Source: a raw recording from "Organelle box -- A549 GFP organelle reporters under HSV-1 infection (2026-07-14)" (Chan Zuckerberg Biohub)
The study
Live A549 human lung adenocarcinoma cells, each well carrying one GFP-tagged organelle marker, are left uninfected or infected with mCherry-tagged herpes simplex virus 1 (HSV-1) at MOI 3 and imaged on a spinning-disk confocal. The collection pairs organelle reporters with label-free phase, nuclear and virus signals.

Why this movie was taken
It is one of 32 infected fields for this marker (18 are uninfected controls), not chosen for what it shows. Top left: GFP labelled EDC4 (P-bodies), but the name is doubtful; the pattern matches ATG101 (autophagosome formation sites) on other plates, so two lines may have been swapped. Top right: label-free phase. Bottom left: viral mCherry, which fills infected cells. Bottom right: Hoechst (DNA). GFP is a maximum projection that may not span the cells' depth; the other panels are single planes. Seven frames, at 0, 3, 6, 9, 12, 15 and 18 h after virus addition; 0.351 µm per pixel. Fluorescence is shown at gamma 0.7 and fixed contrast, and bright parts can saturate. No bleaching, drift or focus correction was added. Cells can move, divide or detach unseen between frames.

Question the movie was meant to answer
Do the GFP pattern, cell shape, viral signal and nuclei change over 18 h after virus is added, and if so, when and in which cells?

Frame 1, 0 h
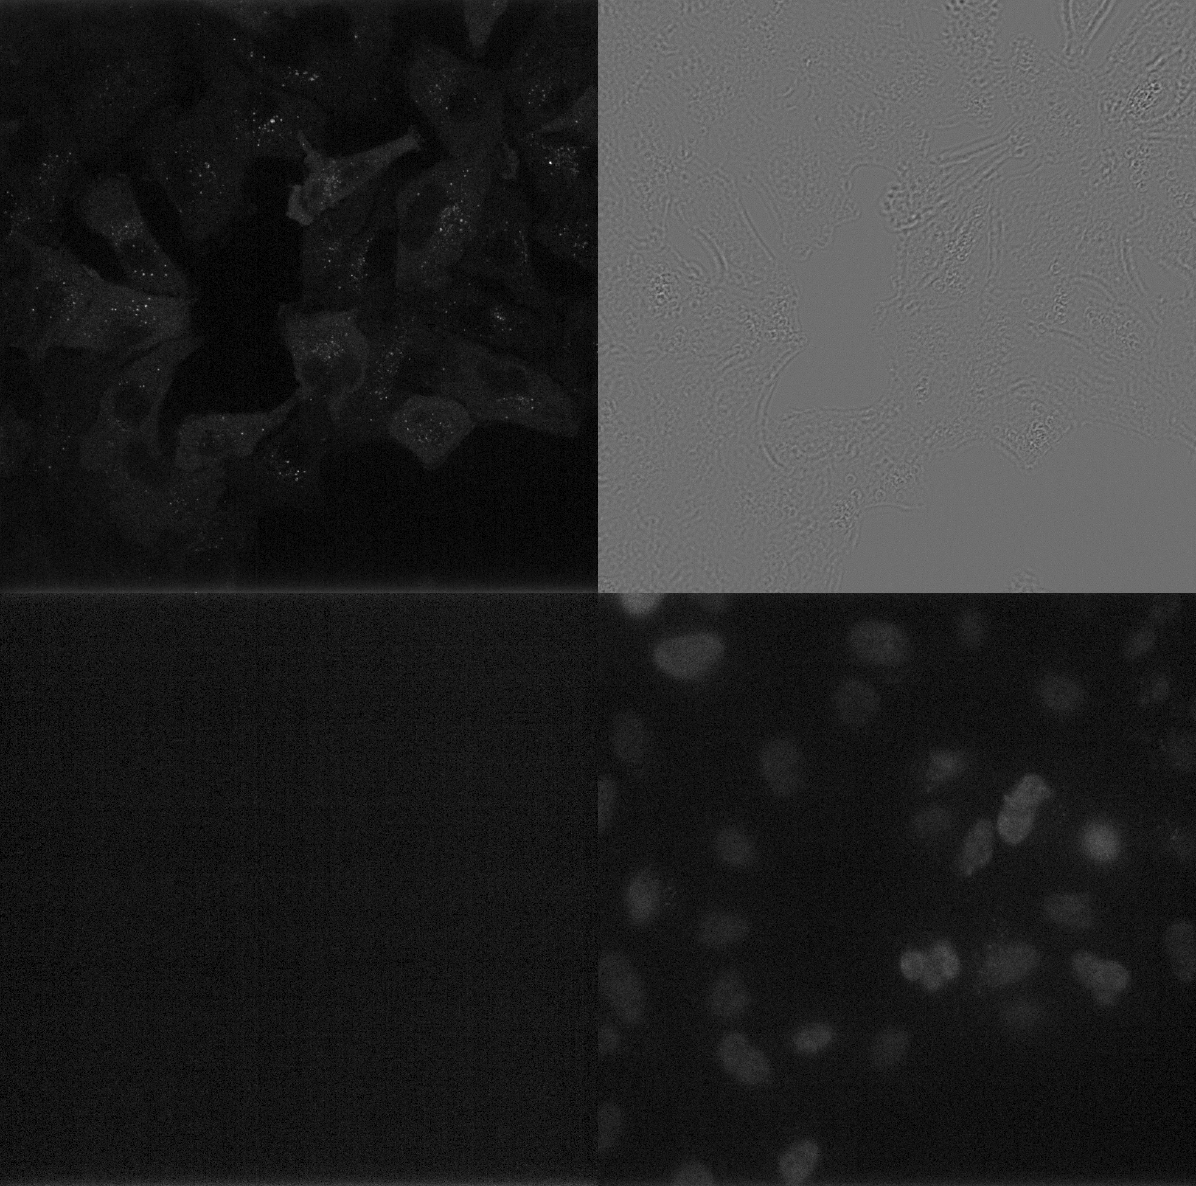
These A549 cells form a flat, loosely joined epithelial sheet at the moment HSV-1 is added, and nothing marks them as infected. They are well spread, bordering two cell-free gaps, with no obvious rounding; the whole frame is out of focus, so fine cytoplasmic and nuclear detail cannot be judged. No mCherry rises above background in any cell, as expected: incoming virions carry too little reporter to see, and the signal must await viral gene expression.

The GFP-tagged protein is split between a diffuse cytosolic pool, which leaves many nuclei as darker ovals, and small puncta that in several cells gather beside the nucleus. If the tag is on EDC4, the puncta are P-bodies, where decapping factors and untranslated mRNA condense; if on ATG101, they are sites where the ULK1 complex starts autophagosomes. This frame cannot decide between them. Most nuclei are ovals and a few are lobed, so irregular outlines here predate infection; their smoothness is at least partly blur.

In other work, HSV-1 delivers its genome to the nucleus, degrades mRNA through vhs, blocks autophagy partly through ICP34.5, builds nuclear replication compartments that push chromatin aside, and rounds cells up. The experiment asks whether the puncta, nuclei and shape change along with viral expression, cell by cell.

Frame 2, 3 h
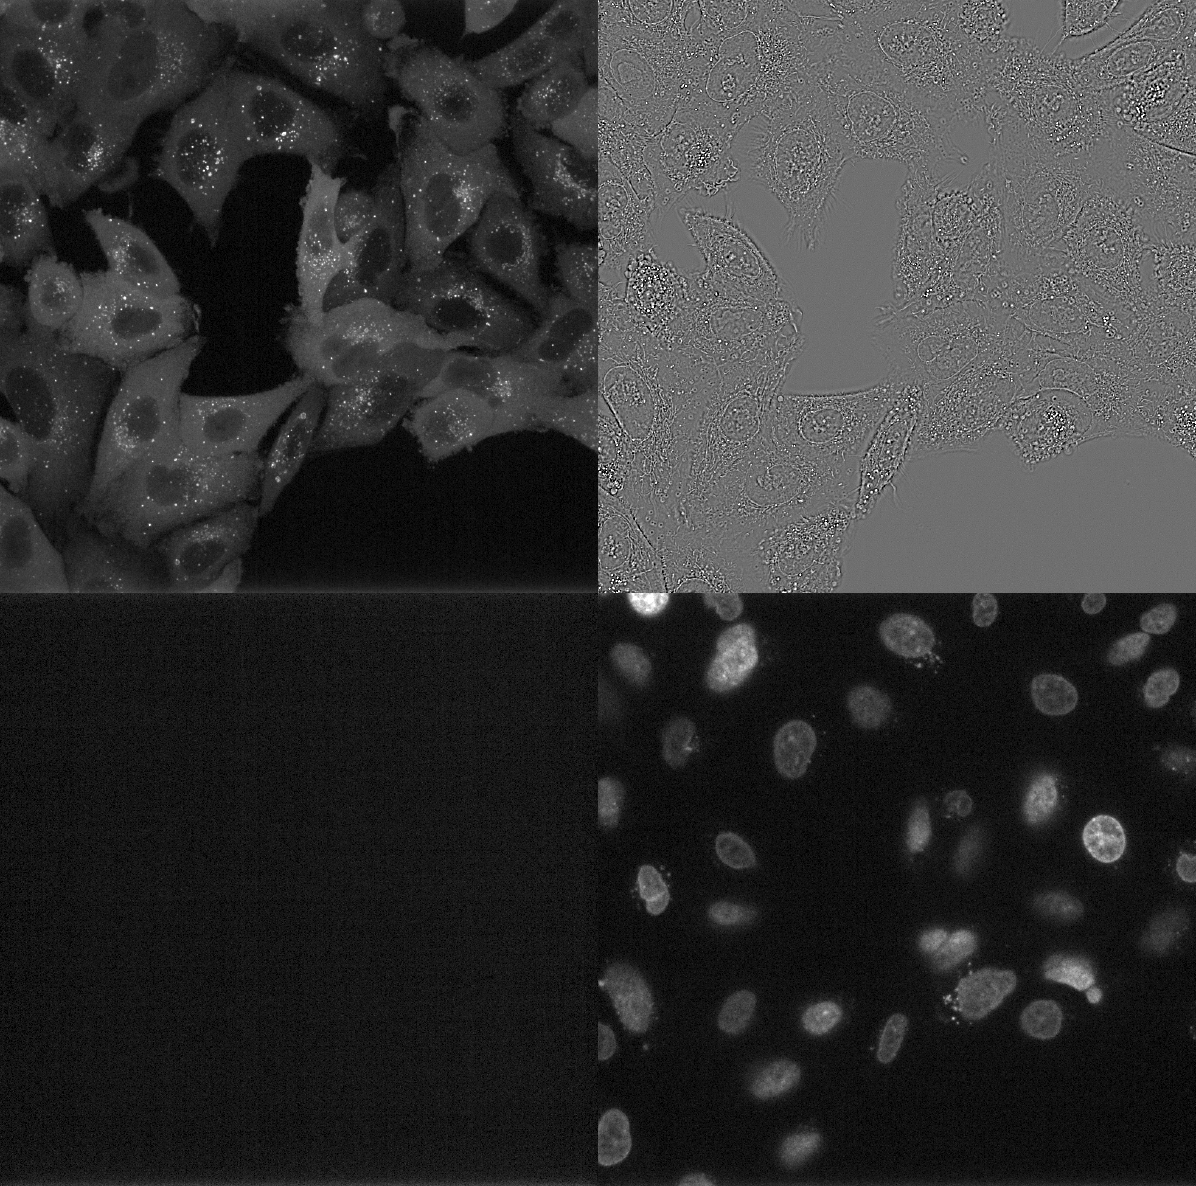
The cells have had 3 h with HSV-1 but are not yet making detectable mCherry, so any infection is still before visible reporter expression. They remain attached and mostly spread, while cells at the gap edges show spiky or ruffled margins and one beside the lower gap is a narrow spindle. Ordinary migration could explain this, since uninfected cells at free edges also ruffle and reshape.

The GFP-tagged protein now appears as many perinuclear puncta over a stronger cytosolic pool, with nuclei clearly excluded. Because GFP, Hoechst and phase all sharpened together, and uninfected fields show no such rise over these 3 h, better focus explains much of this gain; it is not evidence of induction. A few puncta in the spindle cell look ring-like, which hints at protein around vesicles and mildly favours ATG101 over EDC4, without settling it.

Nuclei show fine chromatin texture, and phase resolves nucleoli, with no clear chromatin displacement by replication compartments. Small Hoechst dots beside some nuclei are of uncertain origin; uninfected cells carry them too.

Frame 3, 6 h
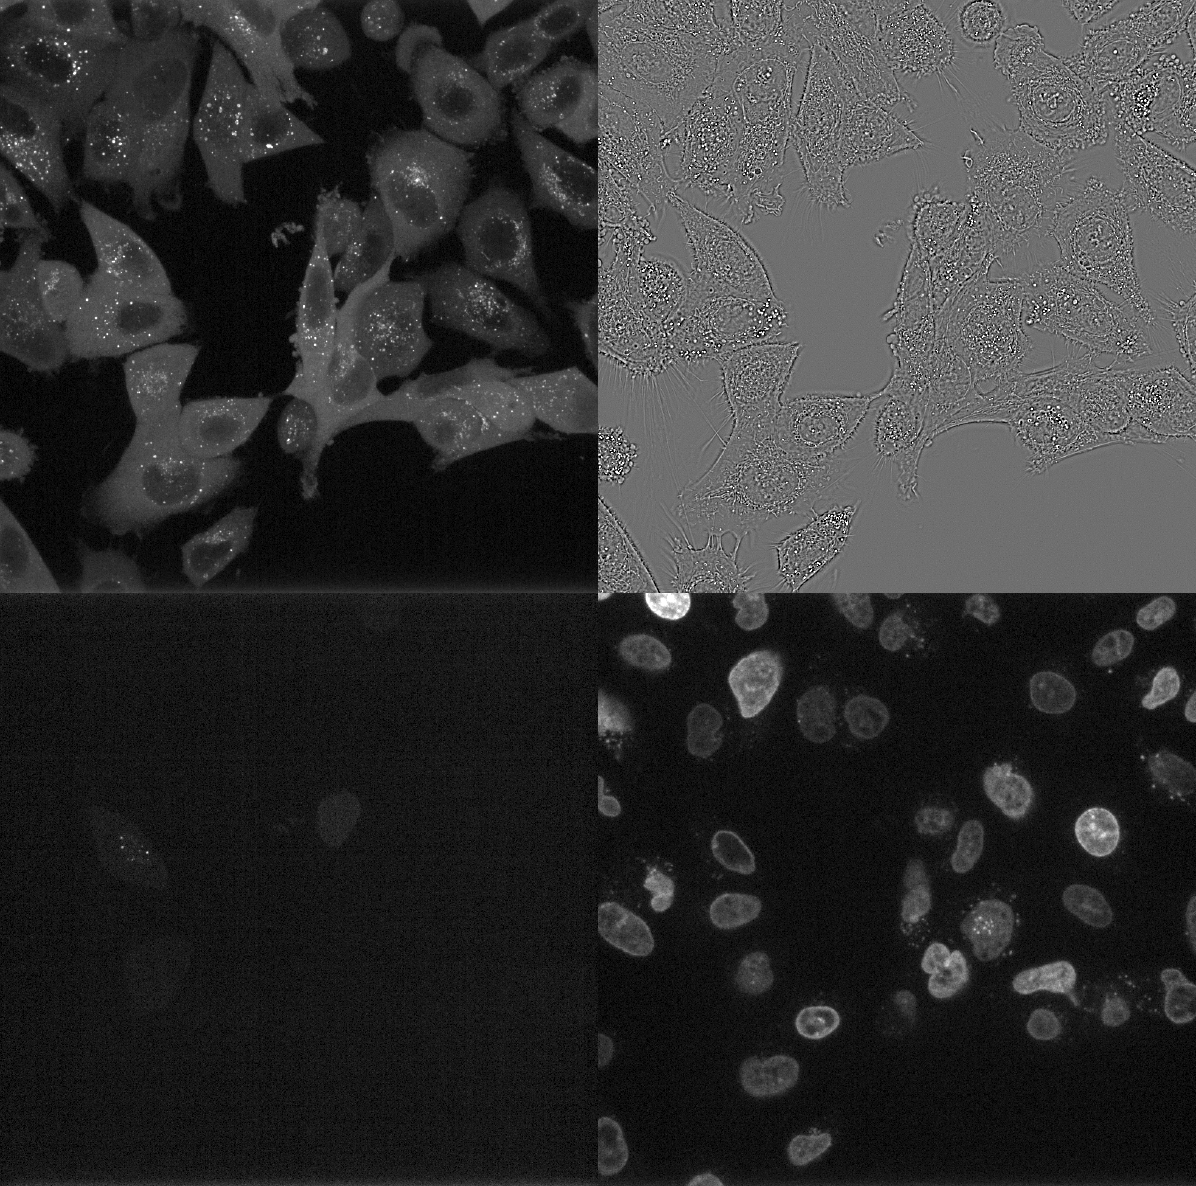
HSV-1 is now expressing its genes at a visible level in a few cells. Faint mCherry has appeared in at least four: the pointed cell at the edge of the central gap, the cell below it, a small cell across the gap and a round one near the top. The pointed cell also carries bright mCherry dots over its nucleus, perhaps concentrated viral protein. Its chromatin, only slightly rimmed at 3 h, now forms a thin shell around a Hoechst-poor interior, as expected if replication compartments are displacing host DNA. A neighbour below has a chromatin rim and central clump without detectable mCherry; nuclear remodelling may precede visible reporter, though one optical section of one nucleus is weak evidence.

The sheet is loosening: cells retract from neighbours, leaving long retraction fibres, the spindle cell has shortened and rounded, and cells now cover about 57% of the field, down from 71% at 3 h. Uninfected fields hold or gain cover over the same hours, so this is probably early cytopathic effect, even though most retracting cells do not yet show mCherry.

GFP puncta persist, including in the mCherry-positive pointed cell, so reporter onset has not abolished them.

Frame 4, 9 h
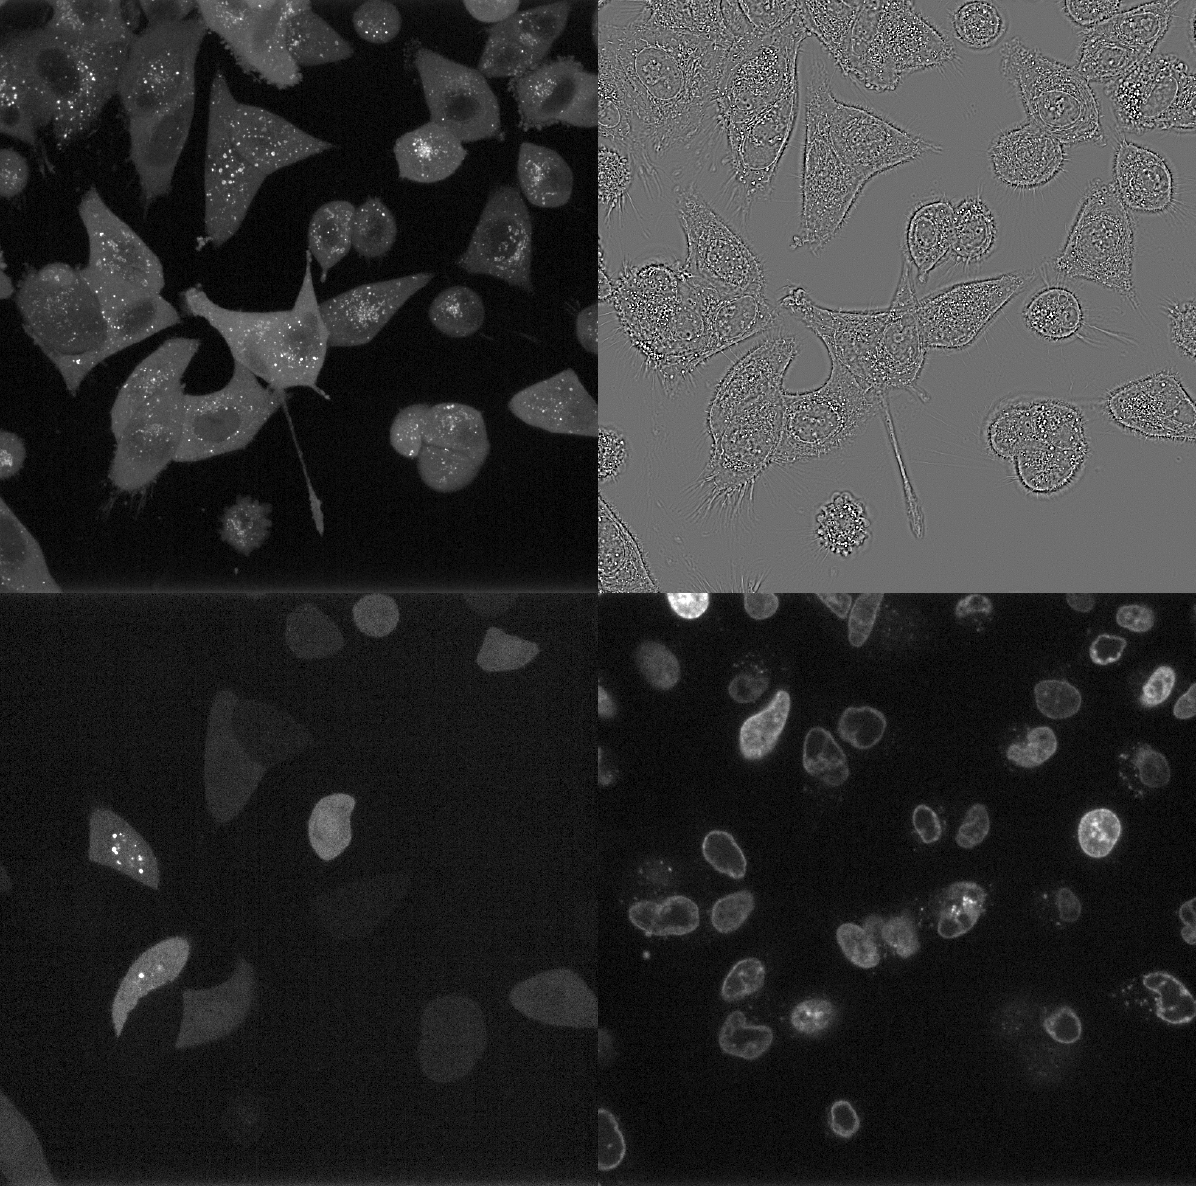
HSV-1 gene expression now reaches at least fifteen cells, though unevenly, together about a third of the area cells cover. The small cell across the gap and the two cells to its left that were faint at 6 h are now the brightest, and new dim cells include the triangular pair and several at the top and lower right. This stagger probably reflects different incoming doses and rates of progression; other live imaging of HSV-1 also finds that onset time and rate vary from cell to cell (PMC6570482). The pointed cell's nuclear mCherry dots have brightened, and the cell below has gained some, so viral product is probably accumulating at nuclear sites.

More nuclei have marginated chromatin around Hoechst-poor interiors, including in the triangular pair, consistent with growing replication compartments. Two nuclei in the left-hand clusters are rimmed although their cells show almost no mCherry, so remodelling can run ahead of visible reporter. The rimmed neighbour of 6 h does not add to this: it is now mCherry-positive, yet its nucleus looks filled again, so its earlier rim may have depended on the plane of focus.

The sheet has split into rounded cells and small clusters, and one cell drags a long tail. Some rounded cells lack clear mCherry, so rounding does not simply track reporter level. GFP puncta persist in positive cells and look coarser in the triangular pair, but their identity remains unresolved.

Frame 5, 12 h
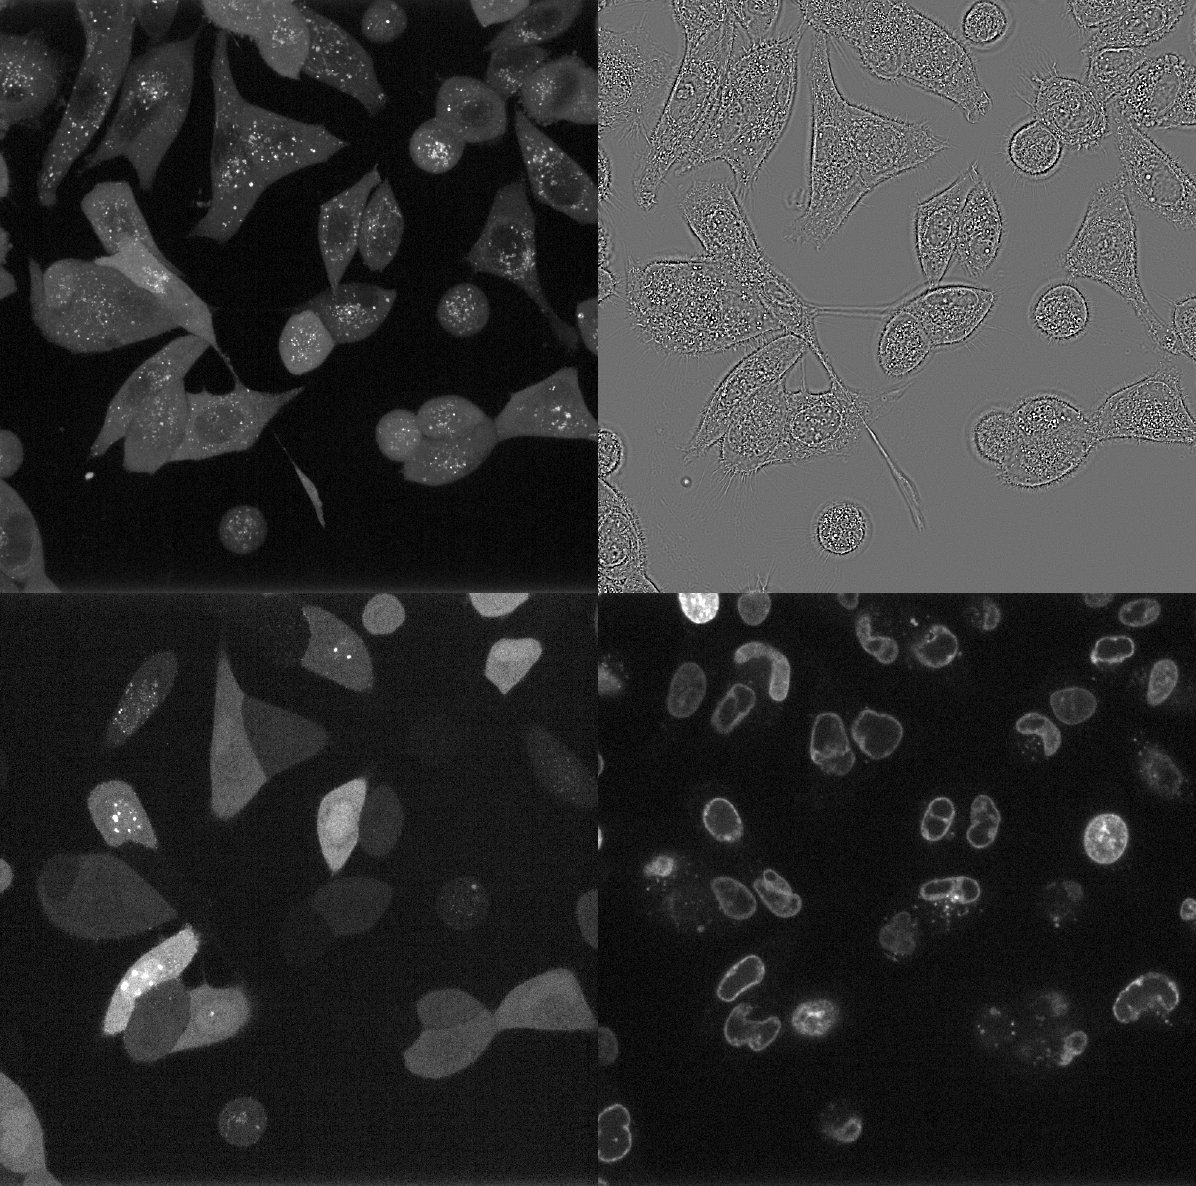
HSV-1 gene expression is both spreading and intensifying: mCherry has risen in most cells already positive at 9 h and now marks about two-thirds of the area cells cover. The crescent-shaped cell below the pointed one has become one of the brightest, and its few nuclear dots have grown into several large bodies, probably viral protein gathering as replication compartments enlarge. A cell at the top has gained two nuclear dots. Finer specks in several dim cells may be different, and some could be cytoplasmic.

Nuclei are remodelling further. In the pair across the gap, chromatin forms partitions between dark lobes inside its rim, as expected if separate compartments expand against each other. A spread, reporter-negative cell to their right keeps textured, filled chromatin.

Cells still move. The two GFP-rich cells beside the gap have parted: one rounded up, while the other apparently travelled about 30 µm across the gap onto the left-hand cluster, its tail stretched to a thread. Its chromatin is rimmed and partitioned although its mCherry is barely above background, so remodelling again precedes clear reporter. Rounding is not one-way either: the pair across the gap has lengthened into spindles. GFP puncta persist in the brightening triangular pair, arguing against general loss with infection, though their identity stays open.

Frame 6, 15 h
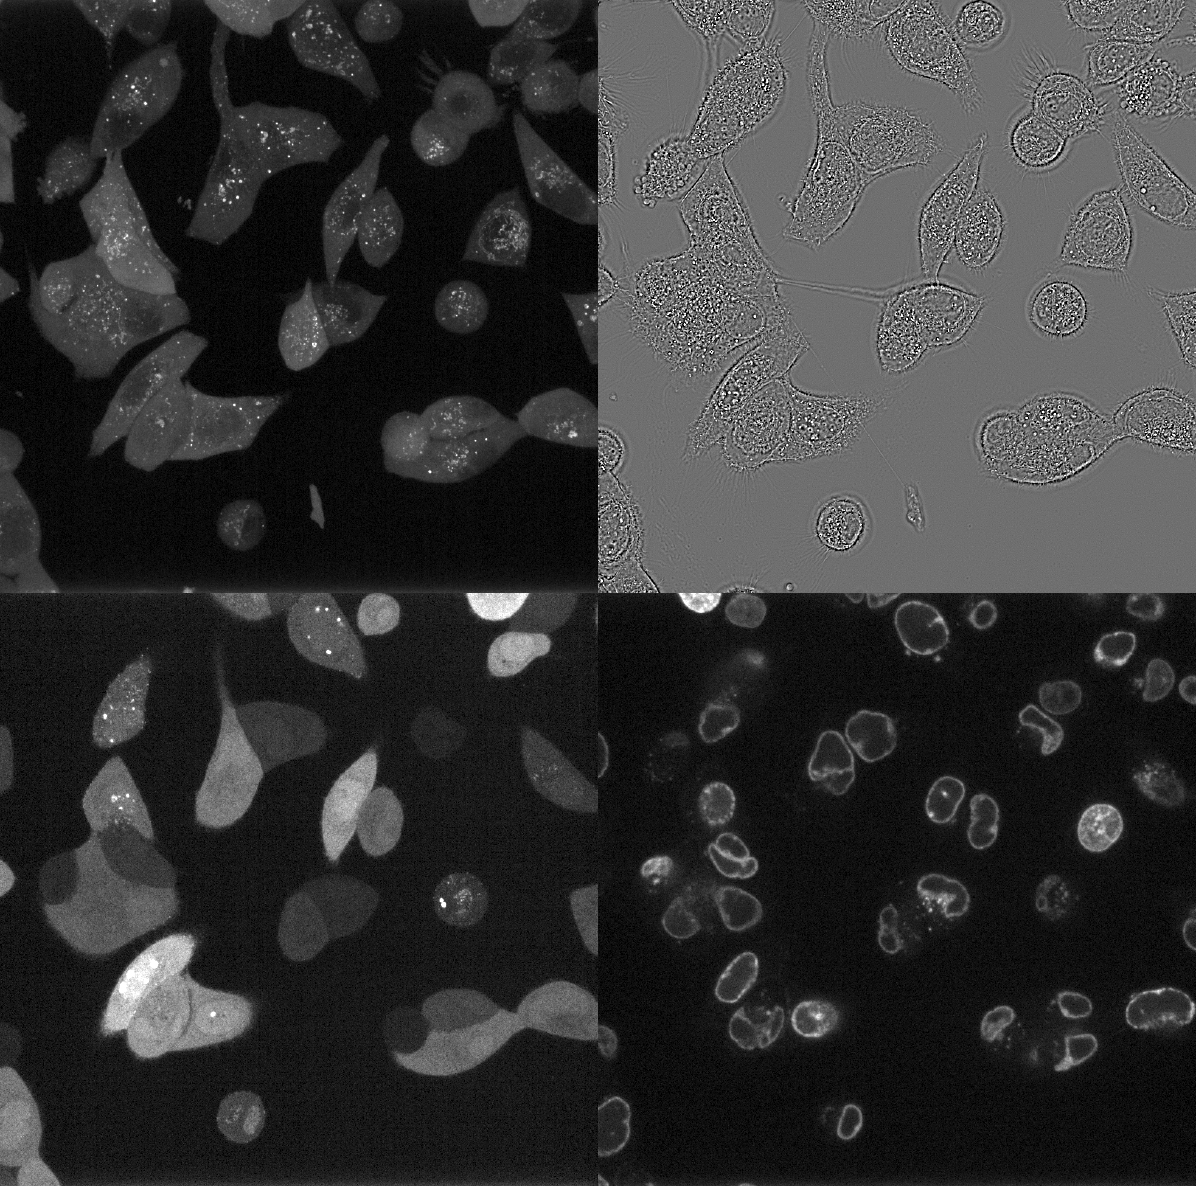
HSV-1 is now mainly intensifying within cells it already controls. mCherry rises about fourfold in the oval cell wedged between the crescent-shaped cell and its neighbour, and similarly in the right-hand spindle. Recruitment has slowed but continues: both GFP-rich cells that parted by 12 h are now clearly positive, at nearly equal levels, and the small round cell touching the spiky one has brightened from a trace. The top cell has gone from two mCherry dots to several, suggesting more sites of viral protein accumulation.

In the left spindle, the chromatin partition seen at 12 h has gone, leaving one Hoechst-poor interior with a residual clump. Replication compartments have probably merged, as described in other HSV-1 work (PMC6546242), though a single plane could miss a partition.

Contraction continues: the left cell of the triangular pair has drawn in its body, leaving a thin tail, and the migrating cell's stretched tail has snapped, leaving a fragment without a nucleus. The spread reporter-negative cell has also become compact while keeping filled chromatin, so shape again fails to track reporter. GFP puncta persist in strongly positive cells; the reporter-negative spiky cell has lost most of its visible puncta, perhaps through dispersal or a change in its depth.

